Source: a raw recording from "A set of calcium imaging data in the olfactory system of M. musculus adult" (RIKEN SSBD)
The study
In vivo two-photon GCaMP imaging of the adult mouse olfactory system (sensory neuron cell bodies, their axon terminals in glomeruli, and mitral/tufted cells), comparing activity during nasal airflow and during odors at several dilutions.

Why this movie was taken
It is one trial of many in that collection, not chosen for what it shows. A living, tracheotomized mouse expresses GCaMP3 (brighter when calcium rises) in olfactory bulb mitral/tufted cells, probably dendrites in glomeruli (inferred). Odor: valeraldehyde 1:100 (inferred from the label 'Var100'), for 12 s. Onset, about 55 s, is an estimate; no stimulus or breathing trace exists. Artificial sniffing, one cycle per 0.6 s (inferred). Both panels show the same 473 x 24 µm strip, enlarged 3x. Top: fluorescence in gray, lightly smoothed. Bottom: dF/F against the 48-53 s mean, 4 µm blur: black no change, red +30%, yellow +80%, white +150% or more, blue -25%, cyan -50%. 257 frames, 0.109 s apart, each averaging 3 scans, cover 48.0-75.8 s of an 81 s recording. No motion or bleaching correction, so movement or drift can mimic signal; detector offset is not subtracted.

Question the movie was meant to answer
Does calcium in these cells change around odor exposure, and if so where, when and in relation to the sniff cycle?

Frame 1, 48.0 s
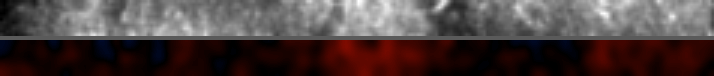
Mitral and tufted cells are the output neurons of the olfactory bulb, and this strip probably cuts through their apical dendrites where they branch inside glomeruli. In mice each glomerulus collects axons from sensory neurons sharing one odorant receptor. These axons release glutamate onto the dendritic tufts, while periglomerular and other interneurons restrain transmission. Depolarization and spikes let calcium into the dendrites, and GCaMP3 reports that rise, smoothed over several hundred milliseconds. Mouse glomeruli are roughly 50-100 µm wide, so this 473 µm strip could cross several, seen here as mottled bright neuropil interrupted by darker gaps, perhaps vessels or glomerular borders.

Because the mouse breathes through a tracheal tube, artificial sniffing sets nasal airflow. Known work shows that airflow alone can drive some sensory neurons mechanically, so glomeruli may pulse before any odor; valeraldehyde should then add receptor-specific input.

The tissue is now in its pre-odor state, about 7 s before the estimated onset, but not uniformly quiet: the dendrites in a central domain, and more weakly those toward one end, sit modestly above their 48-53 s mean, while neighbors stay near it. This may be one phase of airflow-locked activity in selected glomeruli, though one frame cannot exclude spontaneous firing, tissue movement or early bleaching.

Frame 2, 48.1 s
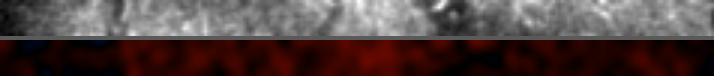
The mitral/tufted dendrites now read about 4-9% above their baseline across most of the strip, instead of mainly in the central domain and toward one end. The clearest gain is in the neuropil between the central domain and the darker end, which was nearer its mean a tenth of a second ago, while the central domain itself hardly changes. A shared rise this quick could be one phase of airflow-driven input reaching several glomeruli within a 0.6 s sniff cycle, with the flanking neuropil following the central domain by about one frame.

Sideways movement explains little of it. The dark cleft near the darker end, perhaps a vessel or glomerular border, looks sharper, and a ring-like profile in the dark gap beyond the central domain looks different, but both stay within about half a micrometre of where they were. Their changed look is mostly noise in a single brief image. A small change in depth could still brighten several domains together, and one rise cannot show a rhythm; only recurrence at the sniff interval would favor activity.

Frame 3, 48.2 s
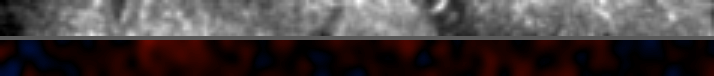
The mitral/tufted dendrites lose most of their shared rise within about 0.1 s. The central domain falls from about 9% above its mean to 2%, and small patches elsewhere dip slightly below theirs. Only the neuropil beside the dark cleft near the darker end stays about 5% raised.

The fall is quick but not beyond the sensor. In beating heart cells GCaMP3 brightens over about 60 ms and fades over about 220 ms [PMC4630588], and this small rise sits on a tonic signal that fades along with it once drive pauses. The tissue's landmarks, including the ring-like profile and a dark notch at the central domain's edge, stay within a micrometre of their places, so sideways brain motion does not account for the loss; movement in depth is harder to rule out. The patch beside the cleft may simply be later in the same cycle, since it also rose after the central domain did.

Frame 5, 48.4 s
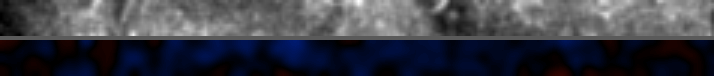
The mitral/tufted dendrites now read slightly below their 48-53 s mean over most of the strip. The dip is deepest first in the central domain, at about -7%, then 0.1 s later in the neuropil between that domain and the dark cleft. The patch that had stayed raised beside the cleft has gone too, which weakens the idea that it was lasting dendritic calcium.

A reading below the mean need not be inhibition. The mean averages several airflow cycles, so a trough between volleys would also fall beneath it, and about 0.3 s from the rise to this dip is roughly half a 0.6 s sniff. The dip also spreads in the same order as the rise did, central domain first and the neuropil toward the cleft about a tenth of a second later, as expected if neighboring glomeruli follow one drive with different delays. Landmarks stay within half a micrometre, so sideways motion explains little; movement in depth remains possible. One half-swing cannot establish a rhythm.

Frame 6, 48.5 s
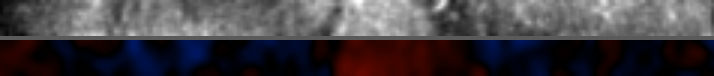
The mitral/tufted dendrites in the central domain probably receive a burst of excitation now. Within about 0.1 s the domain swings from about 4% below its mean to about 8% above, almost evenly across its width, while most of the neuropil on either side stays near or below baseline. The bright core is about 70 µm wide, glomerulus-sized, and the rise stops sharply at its edge toward the darker end, as expected if the dendrites of one glomerulus share input from one receptor type. GCaMP3 can brighten this fast, though it fades more slowly.

With odor still about 6 s away, airflow-driven input or spontaneous firing would be the likely source. This domain was also raised at 48.0 s, so an interval near the 0.6 s sniff is possible but unproven. The notch at the domain's edge and the ring-like profile stay within about a quarter of a micrometre of their places; the notch looks crisper mainly because the dendrites beside it have brightened. The weaker rise spilling into the dark gap may be out-of-focus light from this domain.

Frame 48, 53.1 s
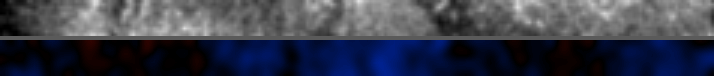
The mitral/tufted dendrites have not settled into a new state over these 4.6 s; they keep a steady beat. Those in the central domain swing about 8% either way around the same mean: over the last half second they climbed from about 10% below it to about 6% above, then fell back, and they now sit at a trough. The beat recurs every 0.60 s, the inferred sniff interval, so the 48.5 s rise was one cycle of it. The trough is the gap between beats, not evidence of inhibition.

The central domain swings most and leads. The neuropil toward the darker end swings less and follows by about 0.05 s next to the domain and 0.12 s beside the cleft, with steps at domain borders. Airflow-sensitive receptor axons driving some glomeruli harder or earlier than others would produce this. Repeat trials of this field have the same period and order, so irregular breathing or pulse is an unlikely pacemaker. Sideways motion is only a few tenths of a micrometre, although rocking in depth is not fully excluded. This pre-odor swing is what an odor response must exceed.

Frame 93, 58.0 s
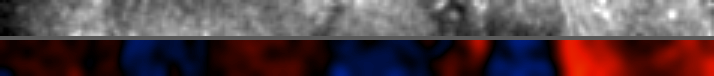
Mitral/tufted dendrites have switched into an odor-driven state, and different glomeruli answer differently. At about 55.1 s the darker-end domain brightens first, reaching about 15% in 0.2 s and then sagging. Within a frame or so the end opposite it follows in two steps one sniff apart: its strongest band climbs to about 32% by 55.3 s and 52% by 55.9 s. It still swings between roughly 30% and 50% through each sniff, far beyond its earlier beat, and a second raised band lies at the strip's very end. A sharp edge suggests one or two glomeruli whose receptor axons are tuned to valeraldehyde.

The neuropil between the central domain and the cleft patch also joins in: its crests grow from about 5% to 20% while its troughs stay near its mean, so odor mainly enlarges its sniff-timed volleys. A small bright spot beside the ring-like profile rises too. The central domain shows little sustained gain, so its earlier rhythm did not predict the odor response.

The dim neighbor drops about 5% within the first sniff, and the patch beside the cleft follows more gradually; both now beat more weakly. Inhibition by interneurons recruited by the active glomeruli is the likeliest reading, since bleaching or slow drift would not begin so abruptly between sharp borders.

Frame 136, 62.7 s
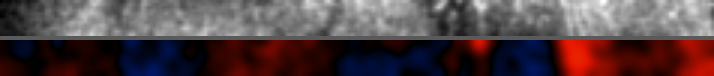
The mitral/tufted dendrites in the responding end glomerulus are still held in a raised-calcium state nearly 8 s after estimated odor onset, so this is a maintained response rather than a single onset burst. Each sniff still renews it, but more weakly: crests have sagged from about 50% above the pre-odor mean near 58.3 s to about 35%, and troughs from about 29% to 19%. Receptor-neuron adaptation is a good candidate, because in mice glomerular responses habituate to prolonged odor while nerve stimulation still works [PMC4585128]; presynaptic inhibition could add to it.

The ripple crests around 62.4-62.6 s, slightly after the central domain. It is about twice its pre-odor size even as a fraction of the brighter signal, so simple movement of a brighter glomerulus would not explain it.

The neuropil between the central domain and the cleft patch still pulses, from near its mean to 12-17% above it every sniff. The dim neighbor and the patch beside the cleft stay 3-8% below their means. Tissue bleaching at one rate could not raise one domain between two lowered ones, so sustained lateral inhibition remains the best reading. The small spot beside the ring-like profile also stays raised.

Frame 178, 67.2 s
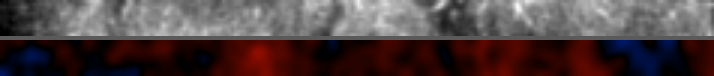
The mitral/tufted dendrites in the responding end glomerulus are shutting down their odor response, at about the estimated end of odor (67 s). Sniff by sniff the crests had sagged from about 35% above the mean at 62.4 s to 30% at 66.7 s, so the decline seen earlier continued slowly to the end. The signal then fell to about 9% by 67.1-67.2 s. Probably valeraldehyde stopped driving the receptor axons, and calcium was pumped out without another strong volley to renew it; a fall over less than half a second is plausible for GCaMP3.

The central domain dips at 66.9-67.0 s and then rebounds on its usual beat, but the responding band does not, so shared movement cannot explain the loss.

The dim neighbor, held about 5% below its mean throughout the odor, swings to about 7% above it between 67.0 and 67.2 s, and the patch beside the cleft moves from about -5% to +3%. Release from lateral inhibition predicts just this reversal as the active glomerulus falls silent. A process in the neighbor brightens with it; the same process was already visible, fainter, before the odor, so it is a brighter dendrite or cell rather than a new focal plane.

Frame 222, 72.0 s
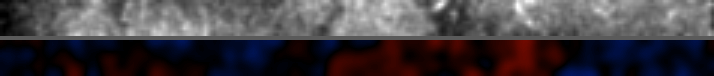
The responding glomerulus has finished its odor response: about 5 s after the estimated odor end, its mitral/tufted dendrites lie at or slightly below their pre-odor mean through a whole sniff. Calcium has probably been cleared without renewed odor drive. The shallow dip reaches much of that end and the central region too, so bleaching or slow drift is as likely as after-inhibition or reduced spontaneous firing.

The central domain still swings, troughing about 12% below its mean near 71.7-71.8 s and returning above it by 72.0 s, while neuropil toward the darker end recovers slightly later. This rhythm therefore outlasts the odor with its size and timing unchanged, as airflow-driven input would predict.

The dim neighbor, suppressed during the odor, now averages about 7% above its mean and stays at or above it through the latest cycle. Its sniff-timed beat, nearly lost under the odor, is back and a little larger than before. The patch beside the cleft also beats fully again, dipping below its mean at each trough but averaging about 2-3% above it. Post-inhibitory rebound of both fits well: each had been suppressed, and repeat trials show the same reversal in the same two places. Slow focus drift could add to the neighbor's gain, but not to the return of its beat.

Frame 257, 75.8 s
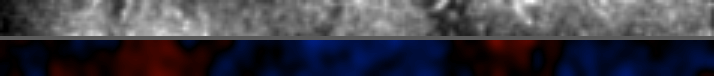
The mitral/tufted dendrites have returned to their odor-free rhythm. In the responding glomerulus they remain a few percent below their pre-odor mean through another whole sniff, almost 9 s after the estimated odor end. The persistence makes after-inhibition alone less likely and favors bleaching, slow drift or lower spontaneous firing.

The central domain troughs at 75.4 s, rises modestly above its mean by 75.6 s, and is falling again by 75.8 s. The patch beside the cleft crests 0.1-0.2 s later, still high as the central domain dips. Neighboring glomeruli driven by airflow at different phases would produce this lag, which uniform movement would not, though uneven rocking in depth could.

The dim neighbor falls to within about 2% of its mean at 75.4-75.5 s, then recovers to about 7% above it. That is its ordinary sniff beat riding on a raised level, with its process brightening and dimming along with the rest of it. So its gain has lasted almost 9 s, longer than a brief rebound would need; a lasting release from inhibition is possible, and slow drift may contribute to the late part. The sustained, local rise during odor remains the strongest evidence for a calcium response, and the sniff-timed beat, odd phases and all, now looks mostly neural too.

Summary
Mitral and tufted cells send apical dendrites into glomeruli, where sensory axons sharing one receptor excite them and interneurons restrain them. GCaMP3 reports the resulting calcium. From 48 to 55 s, before the estimated odor onset, most domains beat every 0.60 s. The central domain swung most, about ±8%, while the future responder beat by only about 3%.

At about 55.1 s several domains changed together. The darker-end domain rose first, to about 15%, and sagged. The end opposite it, probably one or two glomeruli, rose to about 32% by 55.3 s and 52% one sniff later. Its crests stayed near 50% until about 58.3 s, then sagged to 30%, with troughs falling from about 30% to 15%. This probably reflects valeraldehyde-driven volleys renewed by sniffs and weakened by adaptation or presynaptic inhibition. The neuropil between the central domain and the cleft patch answered with larger volleys, about 20% at first. The dim neighbor and the patch beside the cleft instead fell about 4-6% below their means and almost stopped beating. After the 66.7 s crest the responder fell to about 9% within 0.4 s and to baseline within about a second, while the two suppressed domains overshot their means and beat again. The central rhythm continued throughout.

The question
Yes, with limits. Calcium rose from about 55.1 to 66.9 s, matching a 12 s odor, although no stimulus trace confirms it. The rise was strongest at the end opposite the darker end, weaker and pulsed in the neuropil beside the central domain, and brief at the darker end. Two domains between them were suppressed. Repeat trials of this field show the same map.

The activity follows the sniff period. The 0.60 s beat is the same in four trials, and odor onset shifts from trial to trial with the beat, keeping a fixed place in it. Domains keep their own delays, up to about 0.15 s, and odor enlarges the beat in some while shrinking it in others. Sideways motion is only a few tenths of a micrometre. Movement of the whole field would not do this, though rocking in depth may add a little. No breathing trace fixes the phase relative to inhalation.

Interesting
First, the response built in two steps a sniff apart. The second sniff may have delivered more odor or found primed dendrites. The steps recur in the repeat trials, so I am confident of them but unsure of the cause. An odor sensor in the nose, with onset phase varied on purpose, would test this.

Second, odor silenced the sniff beat in two domains and their signal overshot afterward. In awake mice, stronger excitation of some glomeruli goes with stronger suppression of others [PMC11908152], so lateral inhibition followed by release is likely, with moderate confidence. The dim neighbor stayed raised for almost 9 s, which drift may exaggerate. Blocking GABA receptors, or imaging a calcium-insensitive fluorophore alongside, would separate these.

Third, the central domain carried the strongest rhythm without a sustained odor gain, and its neighbors lagged it by 0.05-0.15 s. These glomeruli probably differ in airflow sensitivity or timing. Confidence is moderate. Pausing nasal airflow while the mouse keeps breathing through its trachea would test it. The responder's ripple was present from the first sniffs and did not grow as the plateau sagged.

